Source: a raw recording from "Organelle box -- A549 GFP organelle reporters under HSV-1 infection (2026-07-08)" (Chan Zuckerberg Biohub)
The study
Live A549 human lung adenocarcinoma cells, each well carrying one GFP-tagged organelle marker, are left uninfected or given mCherry-tagged herpes simplex virus 1 (HSV-1) at MOI 3 and imaged on a spinning-disk confocal.

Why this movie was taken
It is one of 21 infected fields (wells B5, C5) with the ATP1B3 marker; 14 uninfected fields (A5, D5) are the controls. It was not chosen for what it shows. Four panels of one field: top left, GFP-ATP1B3 (plasma membrane marker), maximum projection that may not span the cells' whole depth; top right, label-free phase, one plane; bottom left, the virus's mCherry, which fills infected cells, one plane; bottom right, Hoechst (DNA), one plane. Seven frames, at 0, 3, 6, 9, 12, 15 and 18 h after virus was added; 0.351 µm per pixel. Cells can move, divide or detach unseen between frames. Fluorescence is reduced in size and shown with gamma 0.7 at fixed contrast; the brightest parts can saturate. Bleaching, drift and focus are uncorrected. Fields of one well may overlap and are not independent replicates.

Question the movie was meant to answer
Do the plasma membrane marker, cell shape, nuclei and viral mCherry signal change over 18 h after virus is added, and if so when and in which cells?

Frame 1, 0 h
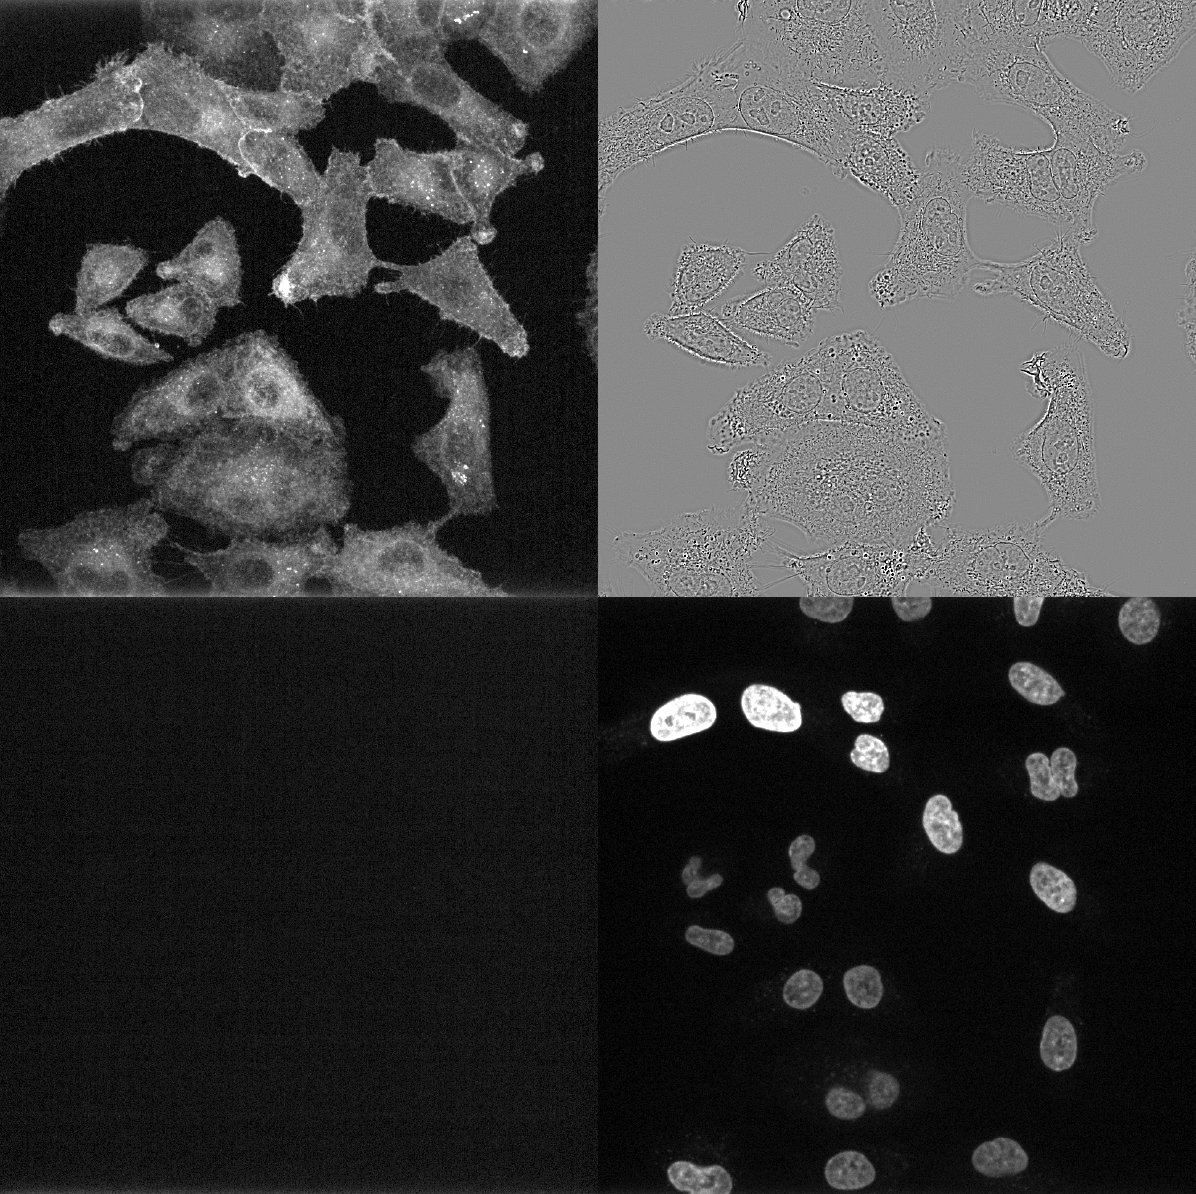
These A549 lung carcinoma cells are attached, spread and in patchy contact, and they show no sign yet of viral gene expression. GFP-ATP1B3 is the β3 subunit of the Na⁺/K⁺-ATPase; the β subunit helps the catalytic α subunit fold, leave the ER and reach the surface, where the pump maintains the sodium and potassium gradients. Here the marker outlines cell contacts, fine edge protrusions and a few bright tips. It also appears across cell bodies and in puncta, probably surface membrane seen from above plus endosomal or secretory pools, which the projection cannot separate.

HSV-1 is known to fuse with host membranes, send capsids along microtubules to nuclear pores and express and replicate its DNA in the nucleus. The mCherry panel is empty, as expected just after virus addition: the reporter must be made by infected cells, so its absence says nothing about which cells have taken up virus.

Most nuclei are smooth ovals with textured chromatin, but several in the cluster of small cells are lobed, and one broad cell appears binucleate. These irregularities and the uneven Hoechst brightness therefore precede detectable infection. The experiment asks whether viral expression is followed by changes in surface-protein distribution, adhesion and nuclear organisation.

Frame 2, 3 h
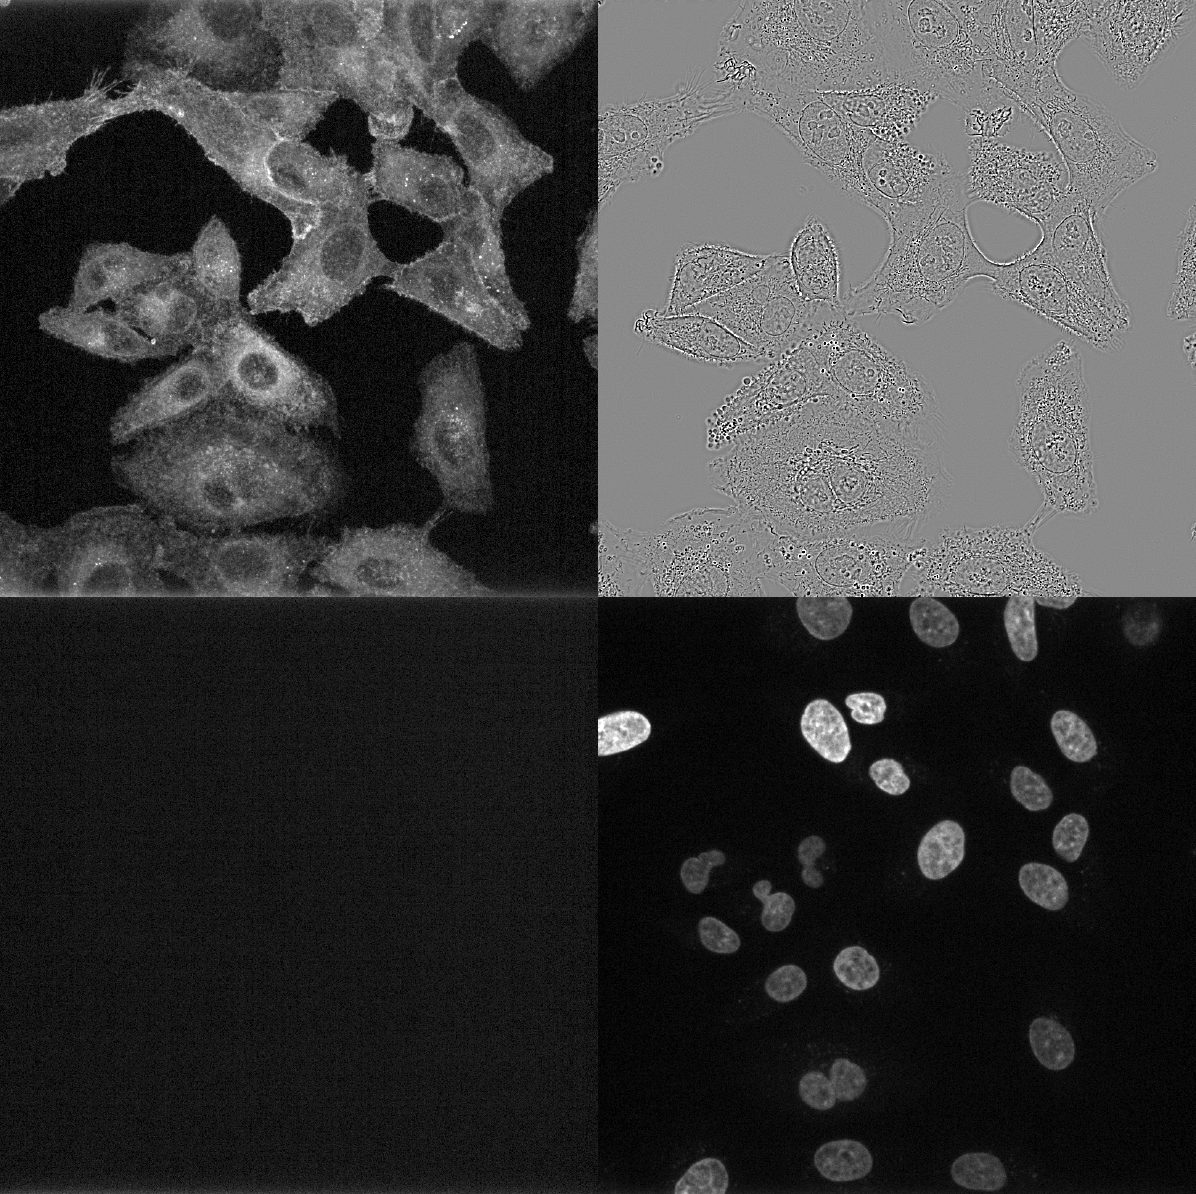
The cells are still crawling and remodelling their contacts, with no detectable viral mCherry three hours after virus was added. In HSV-1 infection generally, entry and the first viral transcription can precede this point, so the dark reporter probably reflects low expression, slow fluorophore maturation or a late promoter, and cannot identify uninfected cells.

The leftmost cell of the upper chain has moved outward, trailing thin ATP1B3-positive fibres where its broad contact had been. The small-cell cluster now meets the pair below it, and another cell has lost its bright tip while spreading a broad edge. This turnover of protrusions and adhesions suits ordinary A549 motility and need not be viral. ATP1B3 still marks edges and contacts.

The two abutting nuclei on the far side of the field have moved apart, apparently in neighbouring cells. Several nuclei look rounder, while lobes persist in the small cells; cell spreading or focal plane could explain this. The brightest nuclei have dimmed, but bleaching or dye loss could do that without DNA loss.

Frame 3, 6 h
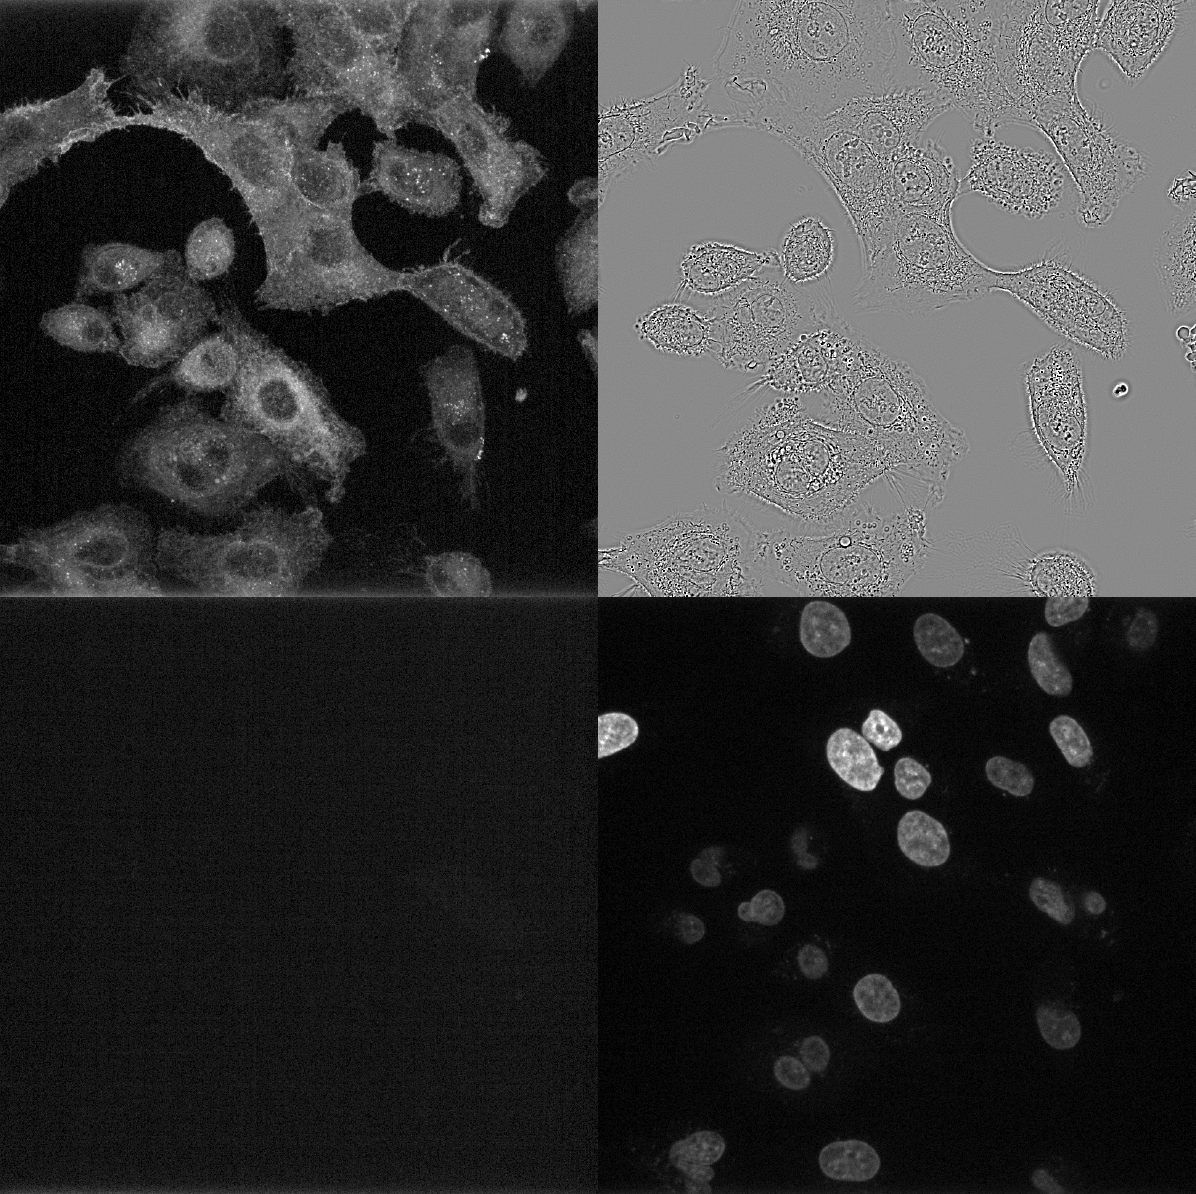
Several cells are now pulling in and rounding, a change in balance between contractility and substrate adhesion, just as the first trace of viral expression appears: very faint mCherry fills the spindle cell at the free end of the upper chain and no other cell. The small-cell cluster has loosened into compact bodies, one of the pair below it has shrunk to a small round cell trailing fibres, and a cell at the lower edge has withdrawn, leaving long retraction fibres. The broad binucleate cell has also contracted, while the upper chain remains spread and joined.

Uninfected cells imaged the same way keep spreading over these hours, so light or handling alone is a poor explanation; the retraction is probably an early effect of infection that precedes visible reporter.

ATP1B3 signal per cell area has fallen by about a quarter since 3 h, against 13-14% in two control fields, so pump loss from these cells may already have begun. Puncta stand out more in several retracted cells, suggesting gathered endosomal or secretory pools, although thicker cells also concentrate signal in projection.

The chain-end cell holds a nucleus and a smaller Hoechst body where two touching cells lay at 3 h, so they may have fused or overlapped. The dim, blurred nuclei of rounded cells probably rose out of the Hoechst plane.

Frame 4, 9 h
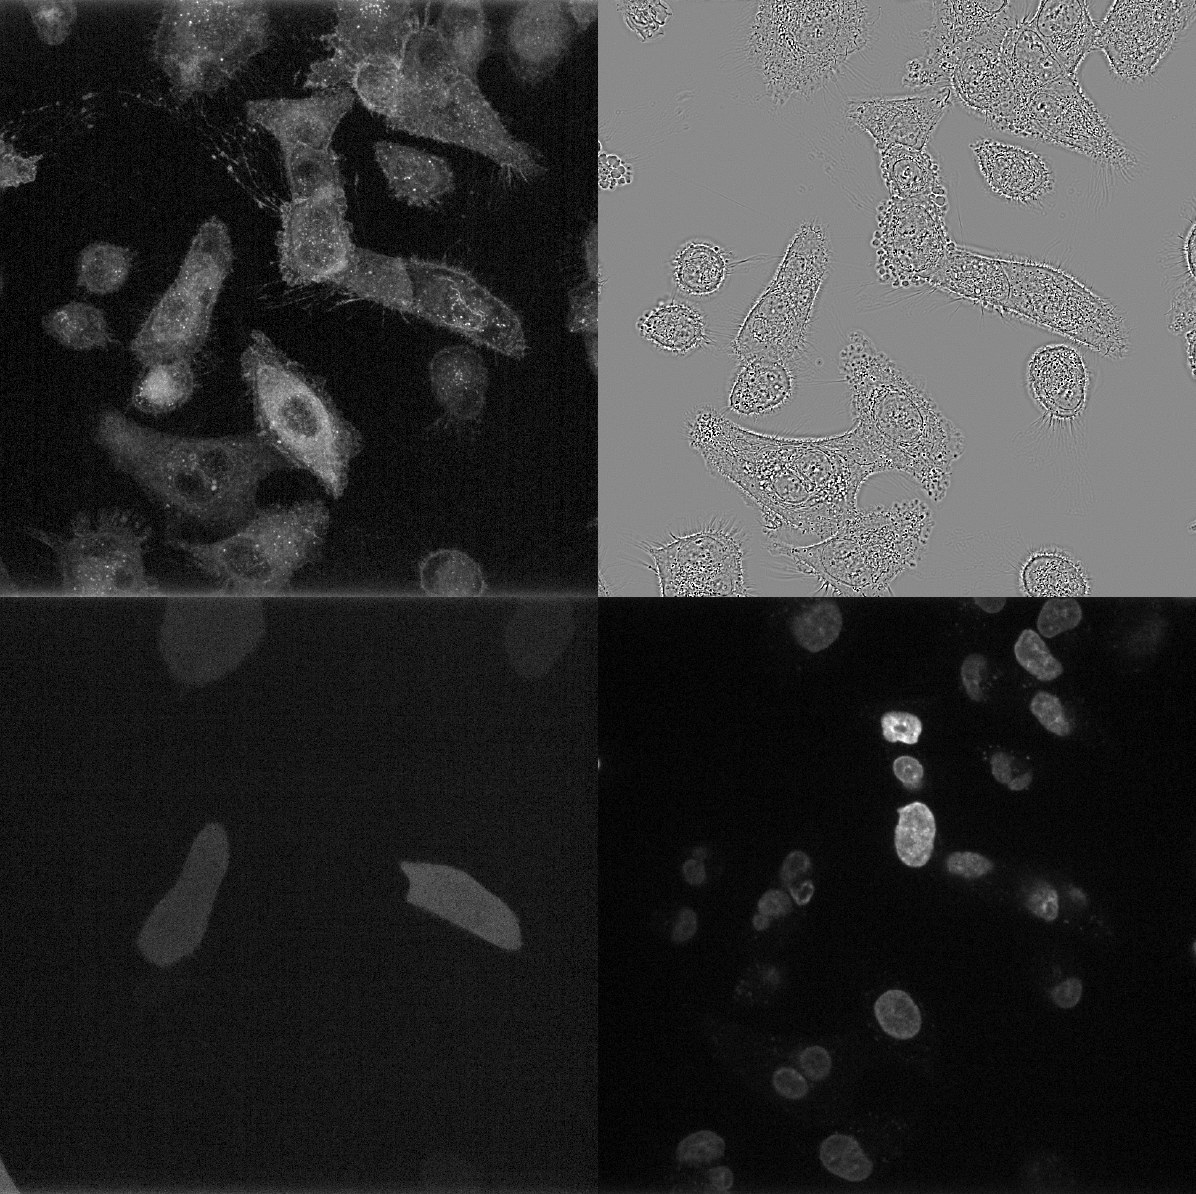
Viral gene expression is now plain: mCherry clearly fills five cells, two of them cut by the upper edge and one in a corner, and is barely detectable in two compact ones. It is strongest in the cell at the free end of the upper chain, where it was a trace at 6 h. Signal stops sharply at that cell's contact with its mCherry-negative neighbour, so expression is asynchronous between touching cells, as known for HSV-1 even at higher multiplicity (PMC5671993).

In the former small-cell cluster, a compact cell and its neighbour are replaced by one elongated body with continuous mCherry over several nuclear profiles. HSV-1 glycoproteins can drive cell fusion, so this may be a syncytium; both source nuclei were already lobed, so the number of profiles does not count cells, and tight overlap is not excluded.

Retraction is now field-wide: cells cover about a fifth less area than at 6 h, while control cells go on spreading. The chain has contracted, begun to bleb and broken from its outer cell, leaving ATP1B3-positive retraction fibres. Most of these cells lack mCherry, so retraction does not track the reporter.

ATP1B3 per cell area has dropped by another quarter while controls hold steady, so bleaching alone does not explain it. The chain-end cell shows puncta plus curved internal ATP1B3 lines, possibly a tubular endosomal pool or membrane folds.

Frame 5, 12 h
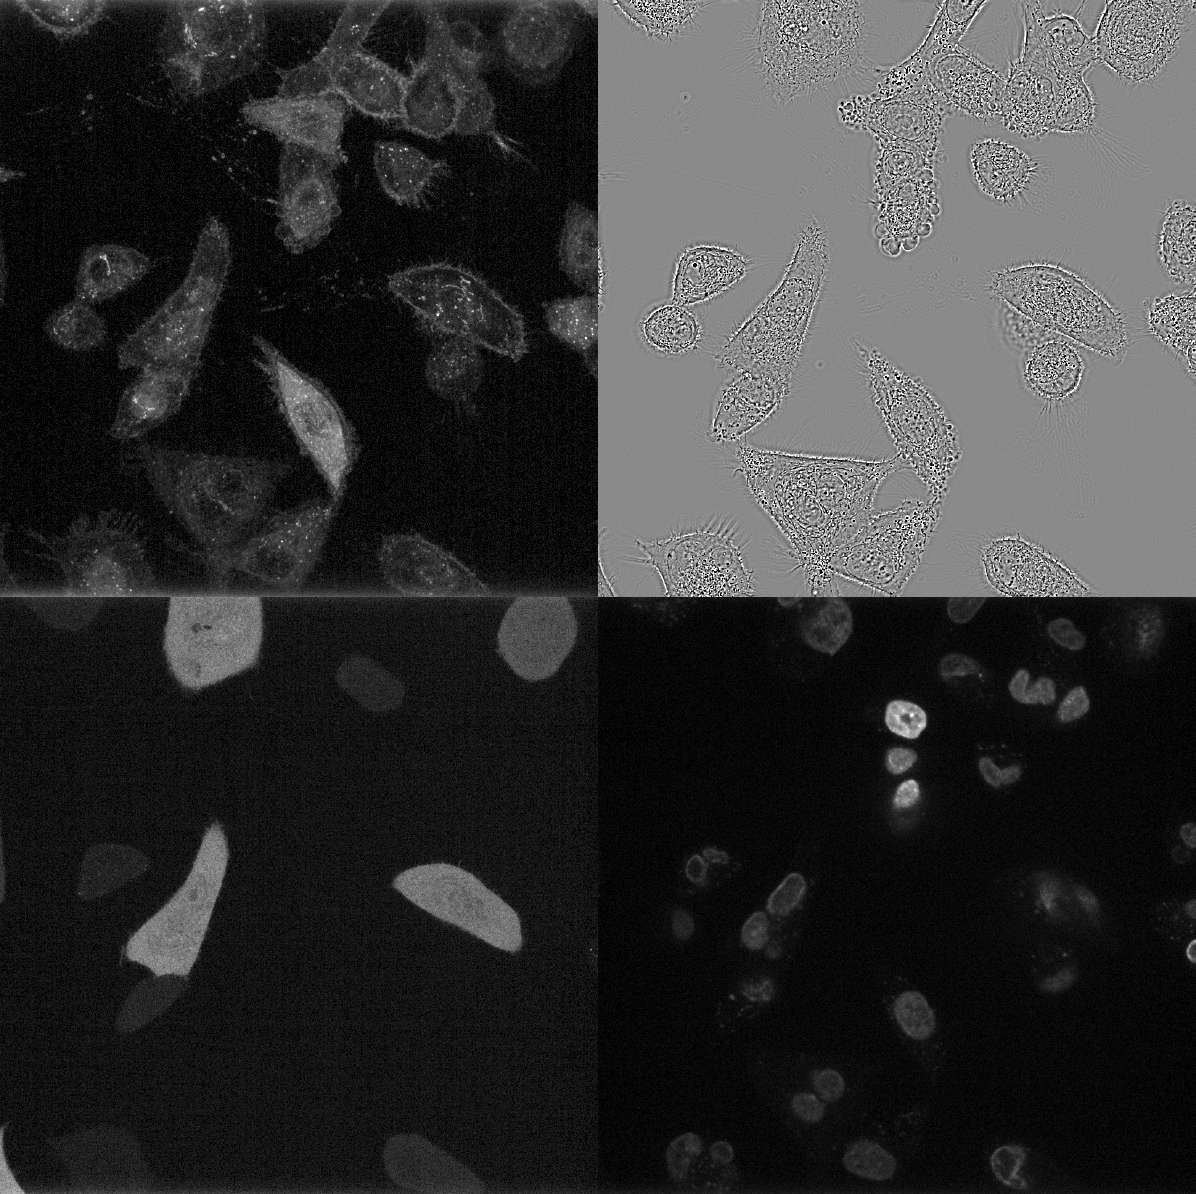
Viral expression is building in the early cells and starting in others, and it does not simply march toward rounding. mCherry has brightened strongly in the cells positive at 9 h, while several neighbours are newly dim. Three dim cells that were compact at 9 h, two then with a trace of mCherry and one with none, have since re-spread, and the elongated body covers more ground, so retraction was reversible.

The elongated body keeps one even mCherry level around two separate large nuclei, favouring a multinucleate cell over a single lobed nucleus. The cell touching it is much dimmer, so these two have probably not fused.

Bright, curved ATP1B3 lines now appear in several reporter-positive cells, probably tubular recycling or secretory membranes, but a fainter one in the reporter-negative binucleate cell shows they are not exclusive. Overall ATP1B3 per cell area has again fallen by more than a quarter. Some positive cells' nuclei have rim-weighted Hoechst, consistent with the chromatin margination that accompanies viral replication compartments (PMC5378911).

The chain has separated from its mCherry-positive end cell, and the cell between has probably rounded into the blebbing body now lying out of focus against that end cell. The chain's own free end still blebs without mCherry, and the large nucleus there has been replaced by a small bright one, less than a third of the area in this plane: condensation or tilting as the cell rounds, from contractile stress or early death.

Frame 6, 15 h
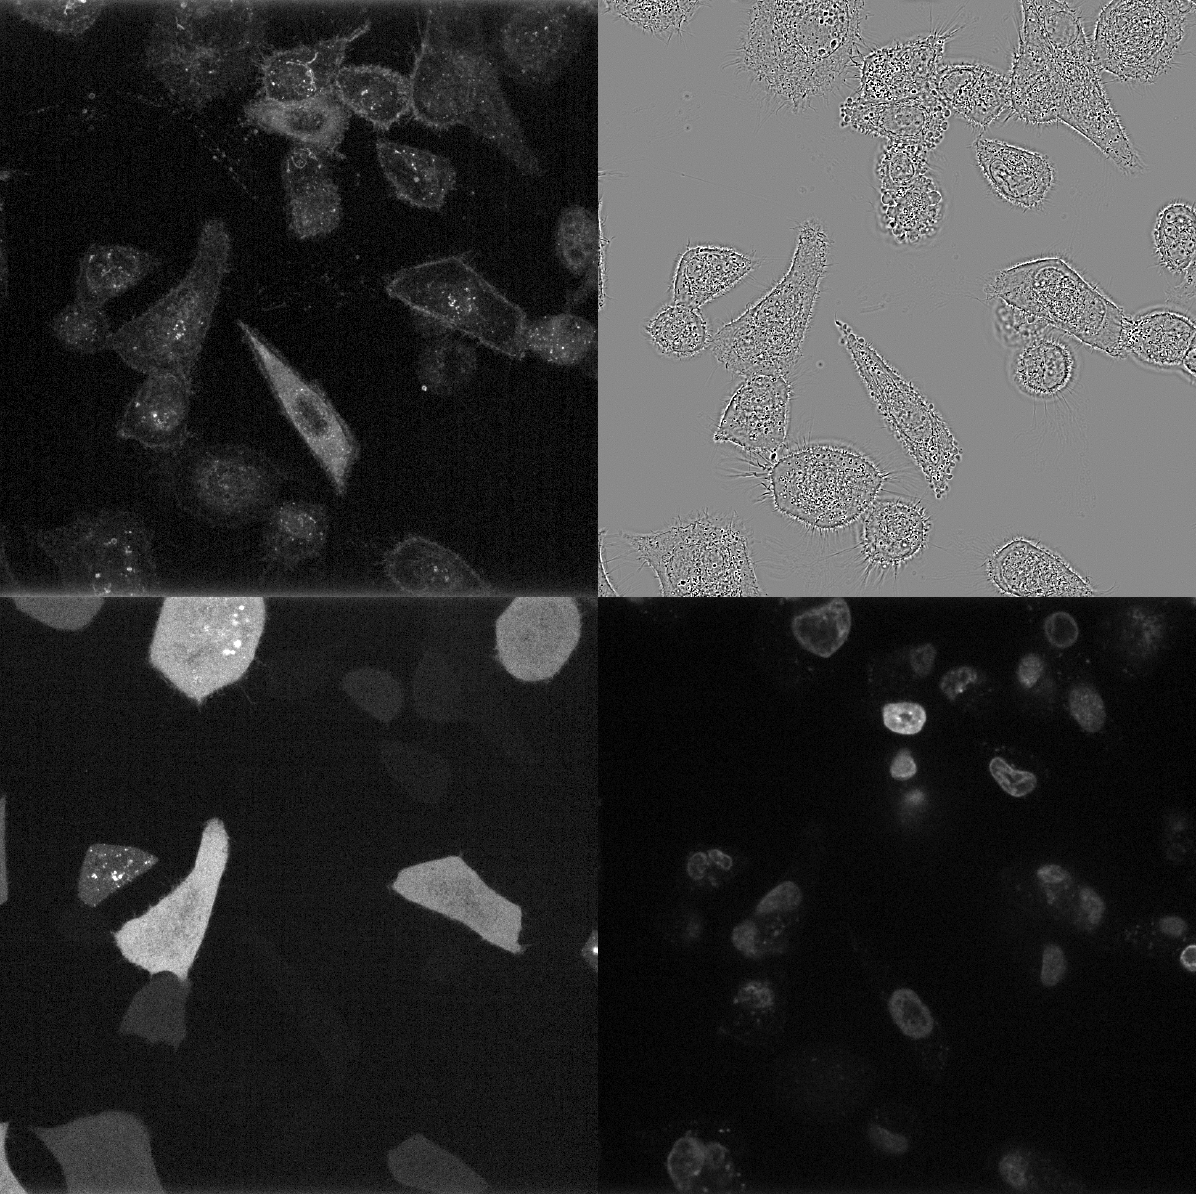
Infection keeps advancing through viral gene expression, now detectable over nearly half of the cell area, and in two cells the reporter is being concentrated into compartments. The broad lower-edge cell has gone from barely detectable to clear mCherry, cells beside the chain are newly dim and the spindle cell shows only a trace, so onset remains staggered. The large upper cell, among the brightest, and the much dimmer small paired cell have gained bright mCherry puncta. mCherry resists acid, so these may be lysosomes or autophagic vesicles, though protein aggregates are possible. The elongated body and chain-end cell, both strongly positive, lack them, so reporter level alone does not explain them.

The curved ATP1B3 lines have given way to coarse internal clusters in the chain-end and paired cells, suggesting that tubular membranes fragmented or cargo collected in endosomes or a dispersed Golgi; a newly dim cell above the chain still shows a bright curved line. The spindle cell has lost about a third of its ATP1B3 since 12 h, before its reporter is more than a trace.

The binucleate cell and its neighbour have rounded and separated from the spindle, leaving retraction fibres, without clear mCherry; reporter still does not predict retraction. A folded nucleus in a newly dim cell now has a sharp Hoechst rim, consistent with chromatin margination, though focus may contribute.

